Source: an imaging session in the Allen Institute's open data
# A small eye movement changes which deep visual cortex cells carry a picture

Three neurons deep in this mouse's primary visual cortex prefer the same photograph, yet they take turns responding to it. One answers when the eye rests a few degrees to one side, another when it is centred, and the third when it rests to the other side. When the eye jumps, the job passes from one cell to another by the next flash.

This was the mouse's first hour with these pictures, so one might expect growing familiarity to reshape the responses. The cells' preferences changed little. A single ordinary eye movement altered the pattern of activity more than the whole hour did. It altered it much less than a new picture did, however, and the mouse showed no clear sign of confusing the two.

## The circuit and the experiment

Primary visual cortex holds a map of the retina. Each excitatory neuron responds to particular arrangements of light and dark in a small patch of that map, its receptive field. The 117 excitatory cells followed here lay in one plane 375 micrometres deep, probably near the top of layer 5. That layer combines input from the thalamus and the upper cortex and sends the result to other cortical areas and to structures that guide action. The cells made the calcium indicator GCaMP6f, which brightens when they fire. Response sizes below are percentage increases in brightness.

The mouse, an adult female with her head fixed above a running disc, had learned to lick for water when a repeating picture changed. Each picture appeared for a quarter of a second, followed by half a second of grey, and an occasional flash was left out. She had trained on other photographs, and today's eight were new. Five minutes of grey screen came before and after the task, and ten showings of a short film ended the session.

She caught 92 of 160 changes, with a median delay of 0.45 seconds, and licked on 6 of 23 sham changes. She was impatient, spoiling 634 of 822 trials by licking early. Each early lick postponed the change, so one picture could repeat up to 160 times. These long runs show what cells do when the screen stays the same and the animal does not.

The cell bodies lie in neuropil, a mesh of axons and dendrites whose pooled glow began to rise about 80 milliseconds after each flash. Left in, that glow makes all 117 cells look responsive. The cell responses below have it removed, and the neuropil is treated as a signal of its own.

## Each picture recruits about one cell in ten

Sixty-two cells (53%) brightened reliably, by at least 2%, at the onset of one or more pictures. Forty of these onset cells answered just one of the eight, and each picture recruited between 8 and 16 cells. The count depends on how much neuropil is assumed to leak in, and ranges from 46 to 74 under other plausible assumptions. The median response to a preferred picture was 5%, and the largest was 48%.

These small groups were enough. The population's activity at a single flash identified the picture 93% of the time in runs held out for testing, against a chance level of 12.5%. Calcium lingering from earlier flashes helped, and the fresh rise alone gave 82%. Such sparseness is usual in visual cortex. It probably arises because a photograph matches few receptive fields well, while inhibition keeps the poorly matched cells below threshold.

## Eye position selects among the cells that prefer a picture

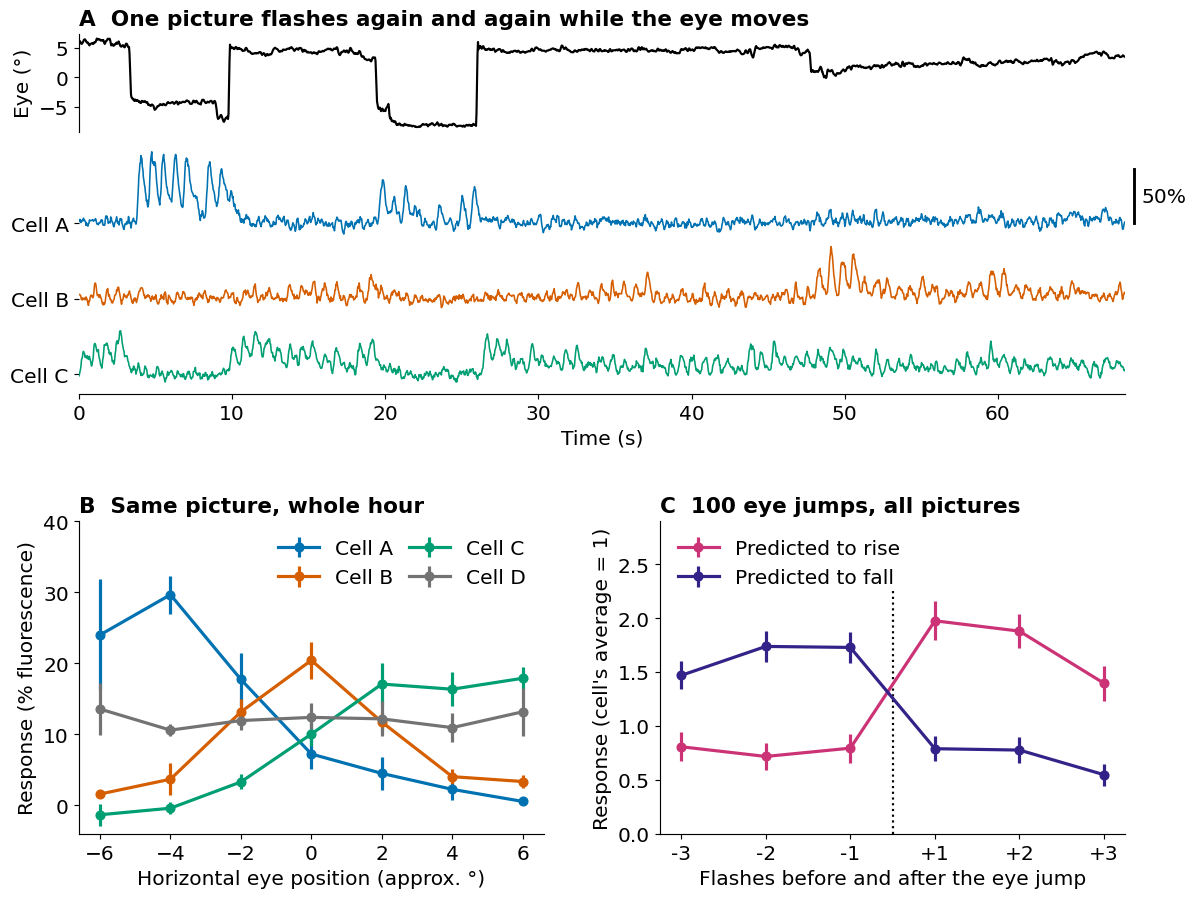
The eye made 255 sideways jumps during the hour, typically of about 8 degrees, and spent nine tenths of its time within a 13-degree range. These angles assume a standard mouse eye and could be off by a third.

Panels A and B show the three cells of the opening, picked as clear examples. Cell A gave a 30% response with the eye 4 degrees to one side and a 2% response with it 4 degrees to the other. Cell C did the reverse. Cell B stayed above half its peak over a window only about 5 degrees wide. Cell D preferred the same picture and was indifferent to eye position.

Eye position affected 37 of the 62 onset cells, beyond anything explained by running, pupil size, repetition, elapsed time, licking or brain motion. In 19 cells it predicted more than a tenth of the flash-to-flash variance in held-out runs, reaching 45% in the best. Running and pupil size together passed that mark in 9 cells, although across all onset cells eye position was not clearly the better predictor. Its effect was concentrated. In the median cell it explained only 3%, and it was weaker when only large calcium events were counted.

The handover was immediate (panel C). Take the cells that, judging from other runs, should gain from a particular jump. Their response rose from 0.8 to 2.0 times their average on the very next flash. Cells expected to lose fell from 1.7 to 0.8. The net change went the predicted way in 82 of 100 jumps. A burst of arousal would not push cells in opposite directions according to where the eye landed.

The likely mechanism is that the jump slides the picture across the retina, carrying an edge out of one receptive field and into another. The alternative is a signal about eye position that turns a cell up or down whatever it sees. The 22 cells that answered at least two pictures help to separate these. Their dependence on eye position repeated well for the same picture (median correlation about 0.7) and less well between pictures (about 0.35), which favours the retinal explanation without excluding some of the other. A guess is that cells like B resemble classical simple cells, which need an edge in an exact place, and that cells like D pool over positions as complex cells do. Receptive fields were not mapped.

## Preferences last the hour

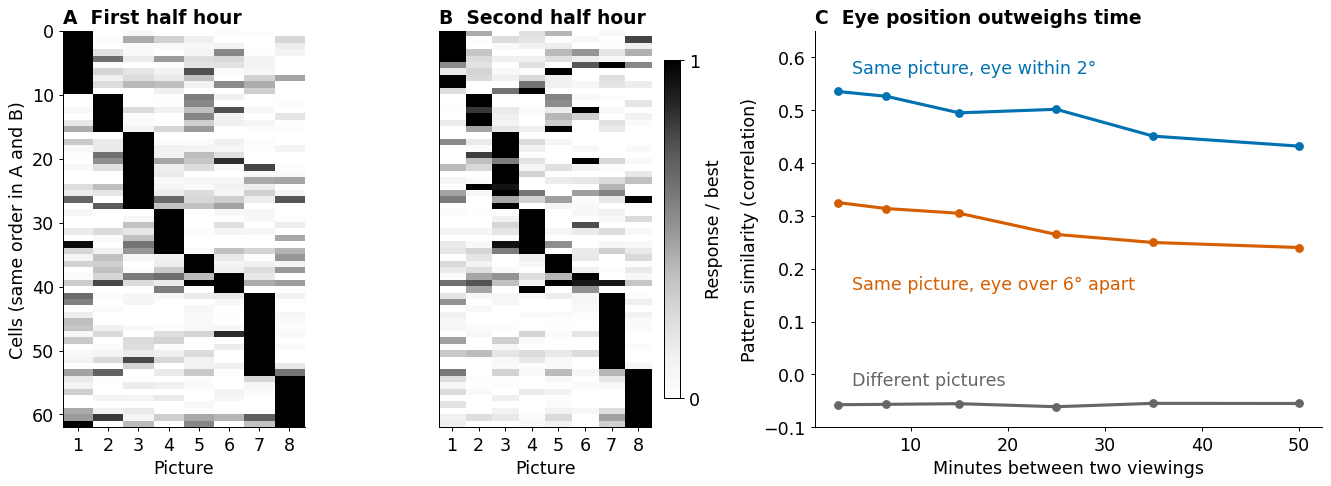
Fifty-one of the 62 onset cells had the same favourite picture in both halves of the task (panels A and B). That is close to the 55 that agreed between alternating runs, where slow change plays almost no part. Among the 29 strongest cells, 28 kept their favourite. Responses to the favourite did not shrink as the pictures became familiar, although the neuropil response fell by about a quarter between first encounters and late ones.

The finer pattern did drift (panel C). With the eye in nearly the same place, two viewings of a picture, each a few flashes long, produced patterns that correlated at 0.54 when less than five minutes apart, and at 0.43 when 40 to 60 minutes apart. With the eye displaced by more than 6 degrees, the correlation was only 0.33 even within five minutes. One degree of eye displacement cost roughly as much similarity as 15 to 20 minutes. The slow component could be plasticity or a gradual shift of the focal plane, since the tissue crept sideways and brightened by about 12% over the hour. Other work has shown that changes in arousal contribute to apparent drift in visual cortex (Sadeh and Clopath, 2022, eLife). Here eye position was a further contributor.

Picture identity survived these shifts, at a cost. A readout trained with the eye to one side was right 90 to 95% of the time on that side and 73 to 77% on the other. The mouse seemed untroubled. Late in a run she licked wrongly on 23% of the 82 flashes that followed an eye jump, and on 20% of the others, a difference well within chance, though a modest rise could have been missed.

This patch of cortex may itself supply much of that constancy. A displaced picture still resembled itself far more than it resembled a different picture, for which the correlation was near zero. The neuropil's response to a flash also rose by only about a tenth after an eye jump, whereas it doubled after a real change.

## Repetition weakens some cells and strengthens others

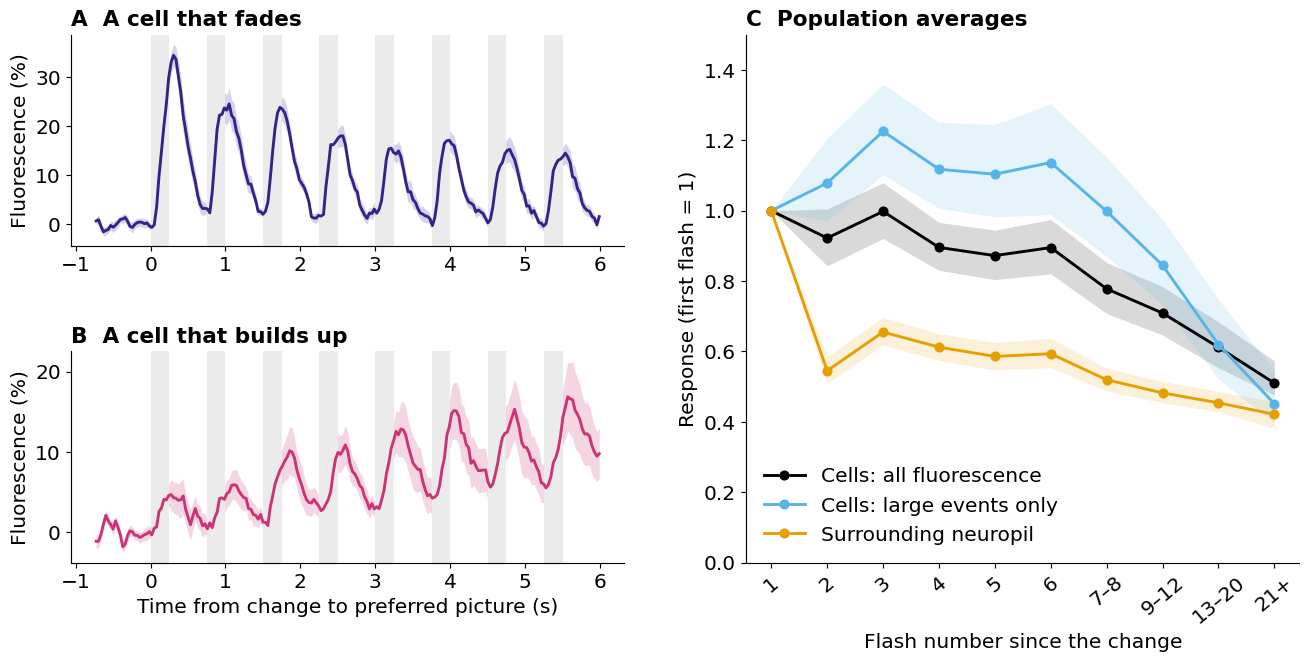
A leading account of this task holds that synapses weaken as a picture repeats, so a new picture announces itself with a larger response (Hu and colleagues, 2021, PLoS Computational Biology). The neuropil behaved that way. Its response dropped to 55% on the second flash and to 42% beyond the twentieth.

The onset cells were more mixed. Their picture-specific response over flashes two to six averaged 92% of the first (95% interval, 86 to 97%), and sank to about half only beyond the twentieth. The early plateau hid opposite trends. Between the first flash and flashes four to eight, eight cells faded, on average from 21% to 11%. Eight others built up, from 4.5% to 9%. Five of the fading cells and one to three of the building ones pass a stricter test that allows for the number of cells examined. A cell's tendency repeated across separate sets of runs (correlation 0.47). The build-up persisted when the eye held still and when no reward was given.

Large, sharp calcium events showed the plateau too. On the second flash they reached 86 to 108% of the first, depending on how fast calcium is assumed to clear (panel C shows the faster case). The steep early drop therefore belongs mainly to the signal shared across the neuropil, which the cell bodies may carry in part, while their responses to their own favourite pictures hold up for several seconds. The later, slow decline coincided with a shrinking pupil, so waning arousal may contribute to it.

In the upper layers, fading and building cells are known to coexist, governed by the balance between parvalbumin and somatostatin inhibitory neurons (Heintz and colleagues, 2022, Nature Communications). A similar balance may operate at this depth. If so, some cells would report that a picture has just arrived and others that it is still there.

## Seven cells answer after the picture has gone

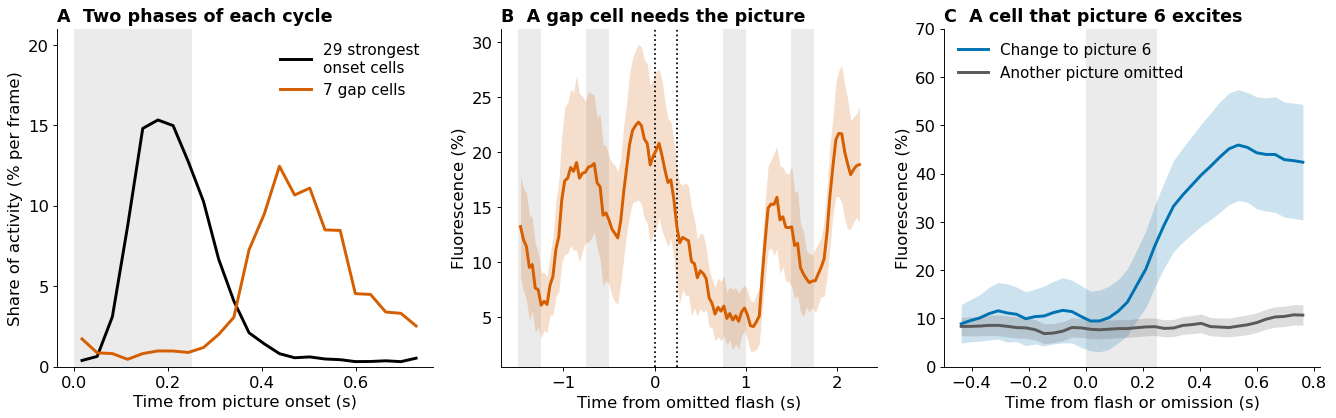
Seven cells (6%) responded to their preferred picture during the grey gap that followed it. The strongest onset cells peaked 0.18 seconds after the picture appeared. These gap cells peaked at 0.44 seconds, about 190 milliseconds after it vanished, and 89% of their detected activity came late in the cycle (panel A, where shading marks the picture). They were selective, firing much less after the other pictures on average. Two were also onset cells for a different picture, so timing depends on the pairing of cell and picture.

Activity just before a flash could be anticipation, and the omitted flashes, 12 to 24 for each cell's picture, test this. When the picture failed to appear, six of the seven stayed nearly silent through the following gap and so did not anticipate the next flash (panel B). They needed the picture to have been there. The probable mechanism is a response to its disappearance. A return to grey reverses every local change in brightness, and it also releases any inhibition the picture had recruited. As a result, the identity of a picture is signalled afresh during the interval the mouse must bridge. Whether she uses that signal is unknown.

Omissions themselves excited almost nothing. At most five of the 117 cells brightened, by only 1 to 2%, and none produced reliably more calcium events. That resembles upper-layer excitatory cells viewing novel pictures, of which fewer than 1% respond to omissions (Garrett and colleagues, 2020, eLife).

## Many quiet cells are waiting for another stimulus

At least thirteen cells were reliably more than twice as active on a blank screen as during the task. Four showed this before the task and nine after it. Few if any did so in both periods, so their spontaneous activity depends on state or history as well as on the screen.

Picture 6, which drove the surrounding neuropil least, was the favourite of 5 of these 13 cells, against 5 of the other 104. This pattern was noticed after the fact and rests on one picture. It might suggest an escape from inhibition, in which a cell favours the picture that recruits its neighbours least, but the most striking of these cells argues otherwise. It was busy on the opening grey screen, and averaged 43% above baseline during picture 6 against 2 to 8% during the rest. A single flash of picture 6 lifted it from about 11% to over 40% within half a second, whereas leaving out a flash of another picture did almost nothing (panel C of the last figure). It was also quiet on the closing grey screen. Picture 6 therefore appears to excite this cell, beyond merely sparing it.

Counting late and sustained responses as well as onsets, the pictures clearly excited 78 cells. Of the remaining 39, the film reliably drove 21. That share (54%) is about the same as among the cells the pictures excited (59%), so silence during the task said little about whether a cell was visual. Eighteen cells (15%) had no clear excitatory response to anything shown. All produced calcium transients at some point, and 13 had faint but measurable picture preferences. Most probably just lacked a suitable stimulus. Cells that never fired would have been missed altogether.

## The cells still report the picture when the mouse ignores it

The mouse ran during 16% of flashes, mostly in one late spell. She caught 75% of changes while still and 20% while running. Running may only have marked a loss of interest, since she largely stopped licking in that spell and caught 6 of 12 changes during her other bouts. Yet the cells identified the picture on 97% of running flashes, against 93% of still ones. In one four-minute stretch she missed all 23 changes, while the population correctly identified the new picture in 20 of them.

Running raised the median onset cell's response by only 16% once eye position, repetition and time were allowed for. Thirteen cells were reliably boosted, one about threefold, and two were reduced. Cell C appeared to double its response during running, but the gain vanished when eye position was taken into account. The true boosts probably reflect the neuromodulation and altered inhibition known to accompany locomotion.

Over the whole task, the cells identified the new picture about equally well on hits (83%) and misses (81%). The size of their picture-specific response did not distinguish the two, although a modest difference could have gone undetected. With the mouse still, the neuropil's response in the first quarter second, before the lick, was 29% larger on hits. About half of that difference went with which picture was shown, and the remainder was too uncertain to count as a stronger change signal. Most misses (39 of 68) fell in the late running spell. They probably arose in how the visual signal was used, since the picture itself was well represented.

## What this patch of cortex passes on

In this one plane of one mouse, deep excitatory cells gave a sparse and stable report of each new picture through the first hour of seeing it. For many of them, the report was tied to eye position, probably through where the picture fell on the retina. About four times a minute, the eye jumped and shifted the work among the cells that preferred the picture. Enough of the pattern survived that a moved picture still looked more like itself than like any other. A later circuit could therefore tell the two apart from these cells alone, provided it listened to the whole group.

